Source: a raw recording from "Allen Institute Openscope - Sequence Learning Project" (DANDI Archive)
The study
Head-fixed mice on a running wheel passively watch three 2 s greyscale natural movie clips (A, B, C) while a multi-plane two-photon microscope images four visual cortical areas at two depths each. Random-order sessions come before and after training with the fixed sequence A-B-C. The study asks whether cortical neurons come to predict a learned sequence, and whether this is common to several areas.

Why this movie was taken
It is one of many recordings, not chosen for its content. It is a training session (one earlier on record), repeats 127-137 of 500, 13 min in. Awake female mouse 687158, 128 days old, Cux2-CreERT2;Camk2a-tTA;Ai93: GCaMP6f in upper-layer excitatory neurons, brighter when a cell fires. Anteromedial visual cortex (AM), 244 µm deep, one plane. Left: fluorescence. Right: dF/F against each pixel's median in this clip, 0% black to +51% white; flickering speckle is noise. Pixels 1.21 µm; 59.32 s, 142 frames about 0.42 s apart, each averaging 4 raw frames, so fast events are blurred. Motion-corrected by the authors, smoothed; bleaching uncorrected. Clips run back to back: A starts at 0.8 s and every 6 s after, B at 2.8 s, C at 4.8 s. Recorded running is 0-1 cm/s.

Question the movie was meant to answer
Which cells, if any, change brightness, when, and is there any relation to the clips?

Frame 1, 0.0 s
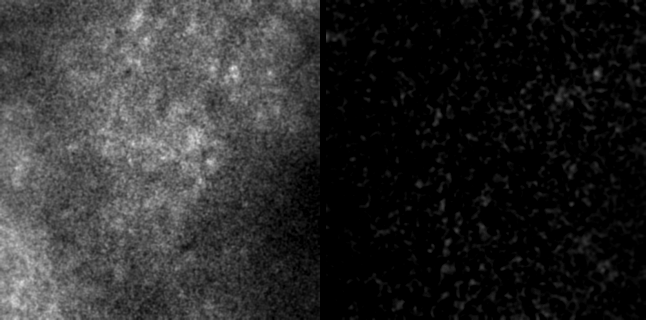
The system is a patch of layer 2/3 in the anteromedial visual area, about 244 µm down, where excitatory neurons receive input from primary visual cortex and other visual areas, along with feedback and recurrent input from their neighbours. When one of these Cux2-lineage neurons fires, calcium enters through voltage-gated channels and binds GCaMP6f, so the cell brightens within a fraction of a second and then fades over roughly half a second to a second as calcium is pumped out. Upper-layer cells typically fire sparsely, so most should be dim at any moment. The experiment asks whether some respond to particular clips and whether repeating A-B-C teaches the circuit to anticipate what comes next; one training session alone cannot separate prediction from ordinary visual drive.

At this moment the end of clip C should be on screen, 0.8 s before A begins, and the mouse is almost still. The population looks quiet: resting fluorescence is mostly diffuse, probably from tangled dendrites and axons, with only a few small bright spots that could be cell bodies or processes. The dimmer zones probably reflect overlying vessels or uneven expression. In dF/F, only weak scattered speckle appears, and no soma-sized patch stands clearly above it, so I cannot identify any neuron as firing strongly.

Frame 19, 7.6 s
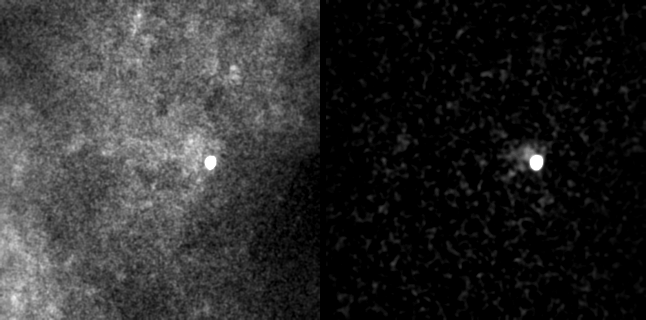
One layer 2/3 neuron now dominates the patch. It probably fires bursts of spikes, letting calcium flood the soma: its GCaMP6f signal is strong by 3.8 s, about 1 s into B, starts to fall as C begins at 5.0 s and is weak, though not gone, by 6.3 s. Around the next A onset, at 6.7 s, it jumps back within one frame and is still intense at 7.6 s. Since the signal had dropped so far, this is a second bout of firing, not lingering indicator. The soma sits on one of the faint resting spots noted earlier, so that spot was probably this cell. At 3.8 s and again at about 7 s, a short thin process beside the soma lights up with it, probably one of its dendrites; the broader glow could be other branches, nearby neuropil or out-of-focus light.

Other cells brighten briefly and separately. Two flash at 0.4 s, before A begins, and one of them is still fading at 1.3 s, so its activity did not start with A. Another fires late in A near the opposite edge (2.1-2.5 s), one at the border around 4.6-5.0 s and one close to the lower edge at 5.5 s. Activity is sparse and unsynchronised. The dominant neuron was not active in the first A, so clip selectivity or prediction is not yet supported.

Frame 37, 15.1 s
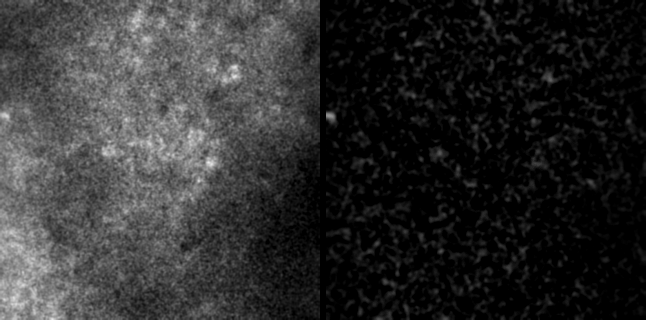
The dominant neuron ends its second bout and falls quiet, probably because its firing slows or stops and calcium is pumped out. Its GCaMP6f signal stays near the top of the display range until 8.8 s, so spiking continued well past 7.6 s, then it is faint at 10.1 s and near its median by 11.4 s. It stays dim through the next A and has no fresh burst in this B, so its two bouts do not follow one clip reliably. A spot beside it stands out at 8.8 s, perhaps a neighbouring cell or a dendrite.

A different central neuron fires late in B, at 10.5 s, and fades through early C. By 11.4 s several sites are bright at once, but their onsets are staggered: this central cell began in B, a patch at a corner was already active at about 9 s, a soma across the patch rose at 10.9 s as C began, and a border cell only at 11.4 s. That argues against one shared visual response. The border cell is bright again at 13.0 s, near A onset, and at 15.1 s, early in B. The tissue at that border holds its position, so these are probably real bouts of firing.

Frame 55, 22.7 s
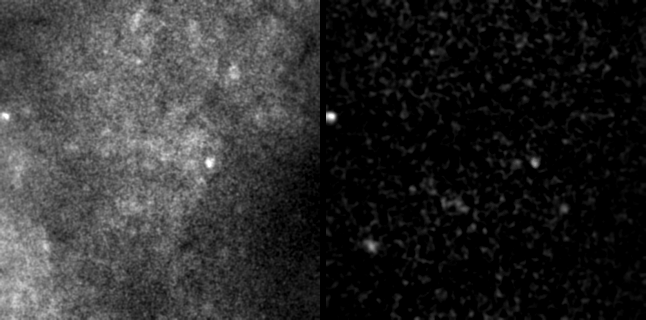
The dominant neuron fires a third strong burst: its GCaMP6f signal is near median at 15.1 s, intense by 15.6 s (0.8 s into B), still intense at 16.4 s, and clearly lower by 17.7 s, during C. It fades over about 1.3 s, much as it did after its earlier bouts, as expected if calcium is cleared once spiking stops. The cell is quiet through most of the next A, then fires a shorter event that peaks at 22.3 s, 1.5 s into B, and is already declining at 22.7 s. It has now been active during B in all four cycles, though in one only as the tail of the strong bout that began around A onset at 6.7 s. A loose preference for B is possible; spontaneous bursting remains an alternative.

The thin process beside its soma lights up again at the 15.6 s onset, which strengthens the reading that it is this neuron's dendrite. Other neurons take turns: two brighten during its burst at 16.0-16.4 s, others weakly around A onset, and another central cell at 19.8 s, 1 s into A. A cell on the opposite side is active from 21.5 to 22.7 s. The border cell goes from weak to strongly bright over the same period while the tissue around it holds position, so its firing is real.

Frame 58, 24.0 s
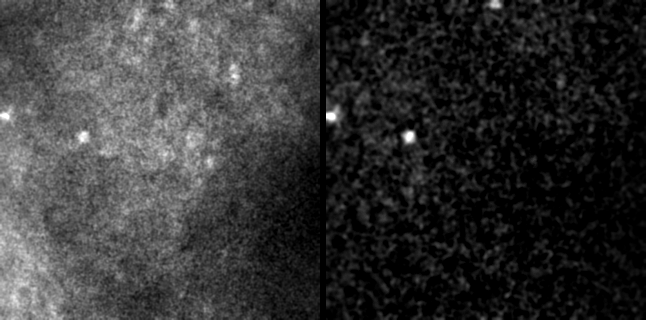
As clip C replaces B, activity passes to different neurons, consistent with brief, sparse firing rather than a population-wide response to the clip. The dominant neuron's moderate event ends quickly: its GCaMP6f signal is close to median by 23.1 s, about 0.3 s into C, so it probably fired only a few spikes. At 23.1 s a neuron far across the patch brightens strongly and is gone by 23.6 s, again suggesting a short burst. Another soma, quiet at 23.6 s, is very bright by 24.0 s, and a cell cut off by the patch edge brightens more weakly.

The border cell dips at 23.1 s, then is bright again at 23.6 and 24.0 s, probably from renewed firing, since the tissue beside it stays in place. A faint diffuse rise on that side by 24.0 s may be neuropil activity. Whether any of these cells follows C needs later repeats.

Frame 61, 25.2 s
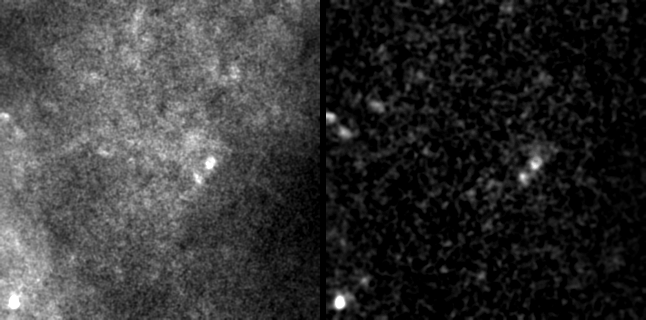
Activity keeps passing between individual layer 2/3 neurons as C gives way to A, with no burst across the whole patch. The soma that was bright at 24.0 s probably stops firing: its GCaMP6f signal fades stepwise and is gone by 25.2 s. A second soma nearby is intensely bright at 24.4 s, late in C, but weaker at 24.8 s and close to median by 25.2 s, consistent with one short burst followed by calcium clearance. The border cell stays active through 24.8 s, then dims.

Other cells rise across the transition. Near the corner, an irregular patch brightens at 24.4-24.8 s, and a compact soma about 10 µm from its centre then becomes very bright at 25.2 s, 0.4 s into A. The patch may be a neighbouring cell or a process, so the corner soma's own burst is clear only once A has begun. Of two adjacent spots, the lower appears at 24.8 s. The upper, which lights by 25.2 s with a slightly hollow centre like a soma whose nucleus excludes indicator, lies exactly where the dominant neuron sits: this is that neuron starting another bout, now early in A. One cycle cannot distinguish a response to A from spontaneous firing.

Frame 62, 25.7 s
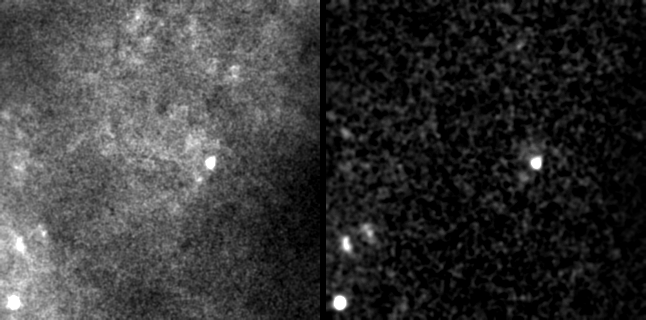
About 0.9 s into A, activity within this small layer 2/3 group shifts rather than spreading. The dominant neuron, the upper of the two adjacent spots, probably fires more spikes: its GCaMP6f signal climbs to very bright as the lower spot fades to a trace. Their different time courses suggest two separate cells rather than one soma and its dendrite. The dominant neuron is thus strongly active in A again, as at 7.6 s, which weakens a preference for B. The corner neuron stays very bright, so its spiking has probably continued into A.

Nearer the corner, two sites at or close to background at 25.2 s brighten within one frame, one strongly and the other more weakly and irregularly, perhaps a soma cut off-centre or a process. Tissue landmarks hold position, so new firing is likelier than tissue shift. The border cell and a nearby soma have meanwhile fallen to near median, while the spot beside the border cell persists only faintly. These rises could be an early response to A, but the cells have different onsets, and one cycle cannot exclude spontaneous firing.

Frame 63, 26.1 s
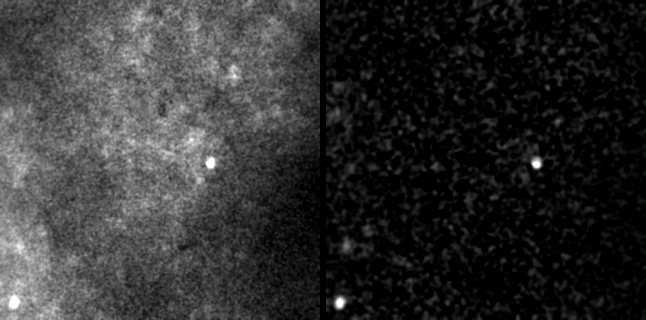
The brief activity beside the corner neuron ends about 1.3 s into A, while the two strongest cells stay active. Both sites that brightened together at 25.7 s fall together, the stronger one to a weak patch and the irregular one to a trace. A few spikes followed by calcium clearance could explain this, since other short events in this patch also lose most of their signal within one 0.42 s frame. The resting structure of the tissue stays as sharp as before, so loss of focus is not needed to explain it.

The corner neuron remains very bright for a third frame, so it has probably fired over several hundred milliseconds rather than in one short burst. The dominant neuron is still bright, but its signal is smaller and its surrounding glow has faded, as expected if firing is slowing and thin dendrites clear calcium before the soma. Its lower neighbour is near median. The differing durations do not suggest a uniform response to A.

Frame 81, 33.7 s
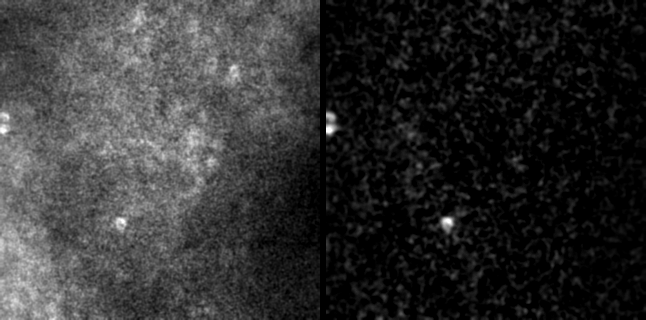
The patch falls nearly silent as A gives way to B, then a few neurons resume firing at different times. The corner and dominant neurons probably stop spiking soon after 26.1 s: their GCaMP6f signals are near median by 27.3 s, 0.5 s into B, and little is active through 28.6 s. By 29.0 s, just after C begins, the dominant neuron is intensely bright again and stays so until 30.3 s, which indicates a separate, sustained bout; a faint rise already at 28.6 s puts its start near the B-to-C switch. It fades through A and is near median by 32.4 s. With bouts in A and now C, and almost nothing in this B, a preference for B looks unlikely.

Two border cells then fire in turn. The upper one is strong from 32.4 s, late in A, peaks around 32.8-33.2 s as B begins and is falling by 33.7 s, just as the lower one reaches its peak. Farther along the same edge another group brightens only around 32.0 s. A separate soma lights up at 33.7 s, 0.9 s into B; its ring shape fits indicator excluded from the nucleus. A single occurrence does not show a response to B.

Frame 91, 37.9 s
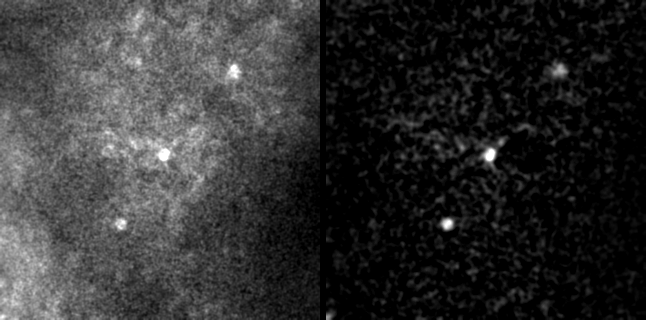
Layer 2/3 firing passes between separate cells through B, C and into the next A, and one ring-shaped soma fires in all three. Its first burst is over by 34.5 s, still in B. It fires again, more strongly, at 35.3 s, 0.5 s into C, loses most of its GCaMP6f signal within 0.42 s, then restarts at 37.0 s just after A begins and peaks at 37.4 s. Three bouts in three successive clips argue against selectivity for any one of them.

Two other somas are bright at 35.8 s, about 1 s into C. The lower had begun with the ring-shaped cell at 35.3 s; the upper fades to a trace by 36.6 s, consistent with a short burst. At the border, the lower cell stays active to 34.9 s and then stops, while its upper neighbour flares separately at 37.0 s. These are alternating cells on steady tissue, not one cell moving in and out of view.

By 37.9 s a central neuron fires intensely. A thin spur from its soma is probably a proximal dendrite. It lies several soma widths from the dominant neuron, which is silent here, and is the cell that fired at 19.8 s, also about 1 s into A. It stayed quiet in the two intervening As, so any link to A is unreliable.

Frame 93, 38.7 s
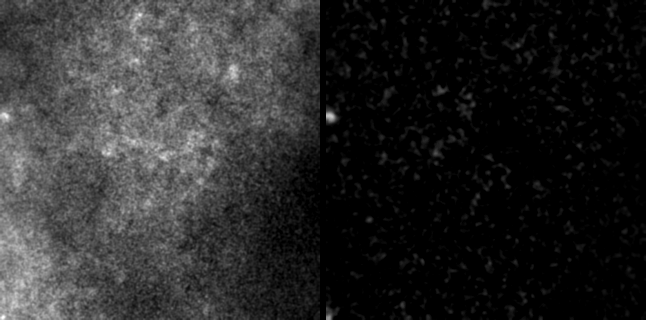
The strongest layer 2/3 neurons fall quiet as A ends, leaving the patch nearly silent except at its border. The central neuron's GCaMP6f signal halves between 37.9 and 38.3 s and is near median by 38.7 s. The ring-shaped soma below it had already passed its 37.4 s peak and is almost gone by 38.3 s. Both losses fit spiking that stopped followed by calcium clearance: the ring-shaped soma also lost most of its signal in one 0.42 s step after its burst in C. Resting structure is slightly fainter by 38.7 s, so a small depth change may add to the dimming, but it is too slight to account for it.

A ring-shaped soma beside the central neuron brightens moderately at 38.3 s only, probably from a few spikes. The upper border cell is strongly bright at 38.7 s, in the frame that spans the switch to B, so its firing cannot be placed clearly before or after the clip. It was also active late in C and at A onset a cycle-third earlier, which argues against a response to B alone.

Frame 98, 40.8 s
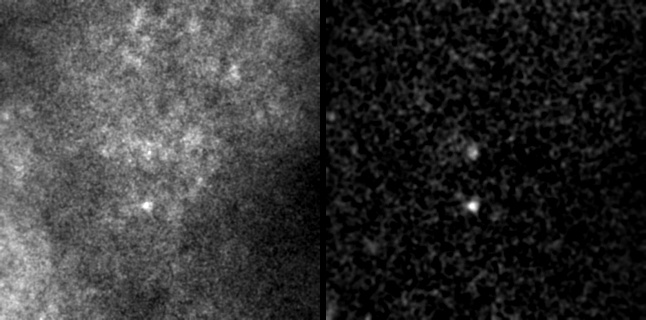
Layer 2/3 firing passes inward from the border during B, with staggered cells rather than a shared response. The border cell probably fires a burst that began around the switch to B: its GCaMP6f signal is very strong at 39.1 and 39.5 s, then decays to a weak trace by 40.8 s. A cell at the lower corner brightens and fades sooner.

About 0.7 s into B, a central neuron switches from silent to intensely bright within one frame, stays strong at 40.0 s, then fades. This is the cell that fired late in B at 10.5 s, not the one active at 37.9 s. Two thin segments, separate from its soma, brighten only at 39.5 s along with a diffuse glow. The lower of them also lit when this soma fired at 10.5 s, so they are probably its dendrites, filled with calcium by back-propagating spikes and cleared faster than the soma. A soma below it climbs from a trace at 40.0 s to strong at 40.8 s, so its rise precedes C. The central neuron was silent in the four Bs between these two bouts, and one further cycle cannot separate anticipation from late B drive or chance. The speckle rising everywhere at 40.8 s is not a population response.

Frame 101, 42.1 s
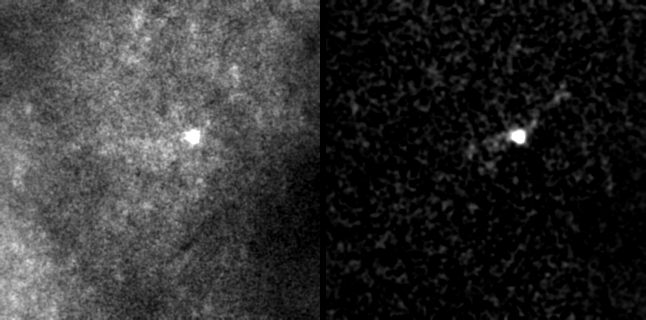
About 1.3 s into C, a single layer 2/3 neuron takes over a nearly silent patch, probably with a strong burst of spikes. Its soma sits on a resting spot that is still at baseline at 41.7 s, and its GCaMP6f signal is intense by 42.1 s. The same soma brightened moderately at 35.8 s, about 1 s into the previous C, so two successive Cs contain a bout, too few to call a preference. A thin, broken line brightens with it and runs several soma widths away, while a fainter, patchier glow appears on the opposite side. The line is probably a dendrite lying in the plane, filled with calcium as spikes propagate back from the soma. The glow could be other branches or neighbouring neuropil.

Before this, the soma that rose in late B drops from strong to a trace by 41.2 s, within C's first 0.4 s, so its activity did not carry on into C. The tissue stays in focus, so this is probably rapid calcium clearance after a short burst. The central neuron fades more gradually. A soma near the border and a cell at the opposite edge each flash weakly in one frame, too briefly to link to C.

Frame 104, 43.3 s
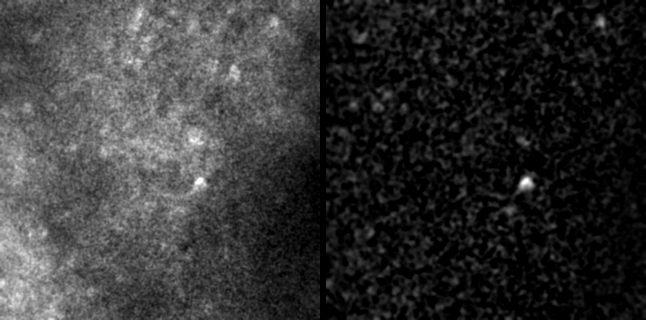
Layer 2/3 firing moves between three neurons as C gives way to A. The central neuron's burst probably ended soon after 42.1 s: its GCaMP6f signal is lower at 42.5 s and only a trace by 43.3 s. The thin process is lost in noise by 42.5 s, as expected if a small dendrite clears calcium faster than its soma, though a weak signal would also drop below detection.

A second neuron, on a resting spot, is strongly bright only at 42.5 s, late in C, probably from a short burst. A third, below the central cell, is moderate at 42.9 s and strong at 43.3 s, about 0.5 s into A, when a faint curved strand leads away from its soma, perhaps a dendrite. It lies at about the place of the lower adjacent spot that lit at 24.8-25.2 s, also across a C-to-A switch, so it may be the same cell. Its rise starts too close to the switch to separate a response to A from anticipation or chance.

Resting structure is unusually sharp at 43.3 s, so a slight focus change may explain weak patches such as one near the far corner. It cannot explain the third neuron, which was already rising at 42.9 s and gained over 40%.

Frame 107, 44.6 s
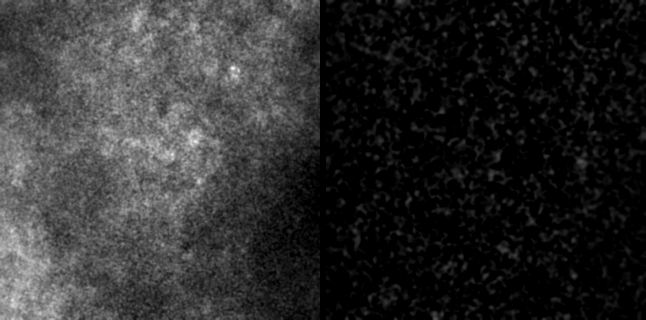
Layer 2/3 falls almost silent for the rest of A, so the clip evokes no sustained or shared response here in this cycle. The neuron below the central cell goes from strong at 43.3 s to near its median at 43.8 s, 1 s into A, and stays there. It probably stopped spiking after a short burst: several other brief events in this patch lose about three quarters of their GCaMP6f signal in one 0.42 s step. The weaker patches vanish as the tissue returns from its unusually sharp plane to its usual one.

A cell at the far border brightens moderately at 44.2 s only, probably from a few spikes. A resting soma still shows its ring shape at 44.6 s without a dF/F rise, so it is visible but inactive. In mice of this line, single spikes often go undetected even in close-up recordings (PMC8060029), so near-silence here means no bursts rather than no spikes. The central neuron that was intense about 1.1 s into the previous A is silent at that point now, further weakening any link to A.

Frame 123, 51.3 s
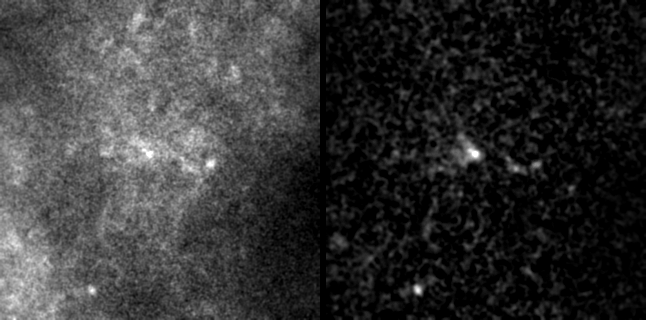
Layer 2/3 stays nearly silent through B, then the dominant neuron of the first half of the recording returns during C after about 14 s of quiet. Its soma is at baseline at 46.7 s and its GCaMP6f signal is intense at 47.5 s, 0.7 s into C, with the same thin process beside it that lit in its earlier bursts, probably a dendrite. It declines from 48.4 s, but picks up slightly at about 49.5 s, during A, and clearly at 50.9 s, as B begins, so a few spikes probably kept coming. The strong cell late in the previous C, at 42.1 s, was a different neuron, so these two bursts do not make a repeated response to C.

By 51.3 s, 0.5 s into B, a central neuron is strongly active with a wedge of surrounding signal, probably its proximal dendrites or neuropil. It is the cell that fired in B at 10.5 and 39.5 s. A thin segment below it and another toward the dominant soma brighten as they did at 39.5 s, which supports their being its dendrites. A lower cell, moderate at 47.5-48.0 s and absent in between, returns strongly, so its bouts span C and B. The central neuron was silent throughout the previous B, so even three bouts in B do not make a reliable response.

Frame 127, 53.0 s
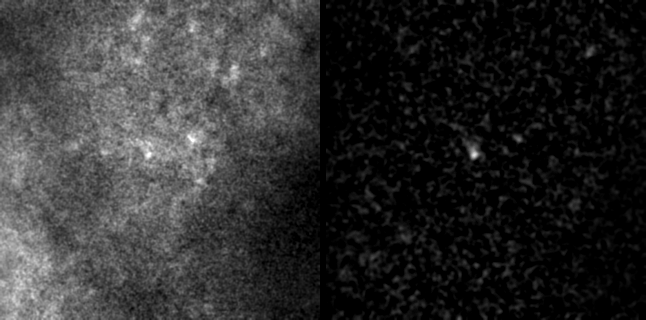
The central neuron's burst peaks and winds down during B, with its spiking probably densest around 0.9 s into the clip. Its GCaMP6f signal is most intense at 51.7 s, then falls stepwise and is clearly weaker by 53.0 s, just after C begins. This smooth decline fits calcium clearance, perhaps with a few late spikes. The surrounding glow fades sooner than the soma, as thin dendrites would, although neuropil remains possible.

A neighbouring neuron on a resting spot joins late. It shows only a diffuse haze at 51.7 s, is strong at 52.2 s and is a trace by 53.0 s, consistent with a short burst. This is the soma that fired with its long process at 42.1 s, 1.3 s into C; firing now 1.4 s into B shows that it is not tied to C. The lower cell is gone by 52.2 s, when a different soma near it flashes for one frame. Both central cells fade before or during the switch to C, so neither shows a C response here. The central neuron's three bouts so far, at 10.5, 39.5 and 51.3 s, all fall in B but at different delays and in only three of nine Bs, so a weak preference is possible but unproven.

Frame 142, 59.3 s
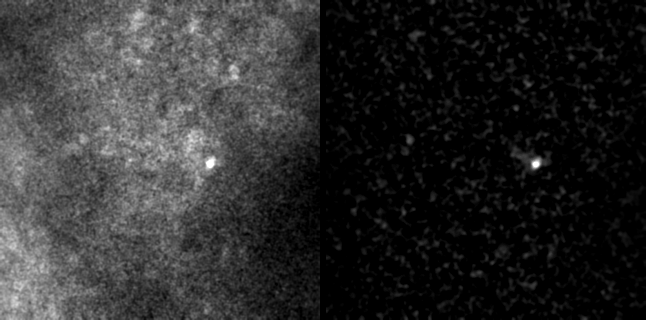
Layer 2/3 firing stays sparse to the end, passing between separate neurons through C, A and B before the dominant neuron fires once more late in B. The central cell is a trace by 53.9 s, 1.1 s into C, when only a cell near the border is clearly bright. No strong neuron appears there, unlike at that point in the two previous cycles, which weakens any link to C. One soma brightens at 55.5 s and two others, moderately, at 56.4 s, all in A. In B, one soma is strong at 57.2 s and fades to a weak patch by 58.1 s, and another, across the patch, flashes brightly at 57.6 s only, consistent with two short bursts.

The dominant neuron shows a faint ring at 58.1 s without a clear dF/F rise, then is intense at 58.5 s, 1.7 s into B and before C. It stays so at 58.9 s and is already weaker at 59.3 s, 0.5 s into C. Its thin neighbouring process lights at the onset, as in earlier bursts. This rise just ahead of C is not evidence of prediction, because the cell's earlier bouts began at many points in A, B and C.

Across the clip, individual cells clearly change brightness, but none I could follow keeps a reliable relation to A, B or C. Weak tuning would need trial averaging.

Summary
Layer 2/3 excitatory neurons in AM integrate visual, feedback and local input. When they spike, calcium enters and GCaMP6f brightens, then fades over about a second. In this nearly still mouse, firing stayed sparse: usually none to three cells at a time and at most about five, turning over within seconds, with no burst across the patch. One neuron fired throughout, with bouts starting at about 3.8, 6.7, 15.6, 22.3, 25.2, 29.0, 47.5 and 58.5 s and a silent stretch from about 33 to 47 s. Other cells recurred less often: a border cell from 21.5 to 25 s and around 33, 37 and 39 s; a ring-shaped soma at 33.7, 35.3 and 37.4 s; a central cell at 10.5, 39.5 and 51.3 s; and a soma with a long probable dendrite at 35.8, 42.1 and 52.2 s. Many more fired once, briefly. The tissue held its position to within about half a micrometre, and depth changes looked slight, so most sudden losses are probably calcium clearance after short bursts.

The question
The movie answers this. Individual neurons clearly change brightness, and the times are given above. No reliable relation to the clips is visible. The most active neuron began bouts in all three clips (about four in B, two in A, two in C, some close to a switch). The ring-shaped soma fired in B, C and A in succession. The central cell's three bouts all fell in B, but in only three of ten Bs and at different delays, which chance could produce. Onsets were spread evenly over A, B and C (23, 23 and 19). Activity at the same point of successive 6 s cycles was no more alike than at other times: the mean correlation between cycles, cell by cell, was 0.01. In area LM of the same mouse, three days later with the same fixed sequence, the same measure was about 0.27, with several sites above 0.75, so repeating responses would have shown. LM was imaged at a shallower depth, so this is not a clean comparison of areas. In V1, natural-movie responses are sparse, well-timed episodes that vary in strength from trial to trial (PMC8397750), and single spikes often escape detection in this mouse line (PMC8060029). Ten cycles therefore cannot exclude weak or unreliable tuning, and one session cannot test learned prediction.

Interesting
First, one neuron produced repeated bouts, often lasting more than a second, then was silent for about 14 s and returned, while most neighbours fired once or not at all. It may be more excitable, receive strong recurrent input, or follow internal state; I am confident of the bouts, not the cause. Tracking it through grey-screen periods with pupil and face video would help separate these.

Second, thin processes brightened repeatedly with the same somas. A short process lit beside the most active neuron at the start of at least five bouts (3.8, 7.2, 15.6, 47.5 and 58.5 s), and a segment well away from the central soma lit in all three of its bouts. This recurrence makes them probable dendrites filled by back-propagating spikes; a long line at 42.1 s is a further candidate. They faded before the somas, as small compartments would. Faster imaging and a depth stack would test continuity and timing.

Third, one soma fired in three successive clips, 33.7 to 37.4 s, and in no others. Such clustering in time rather than by clip could reflect slow changes in excitability or local input; confidence is low, from one episode. Comparing the timing of bouts with arousal over the whole session would test it.

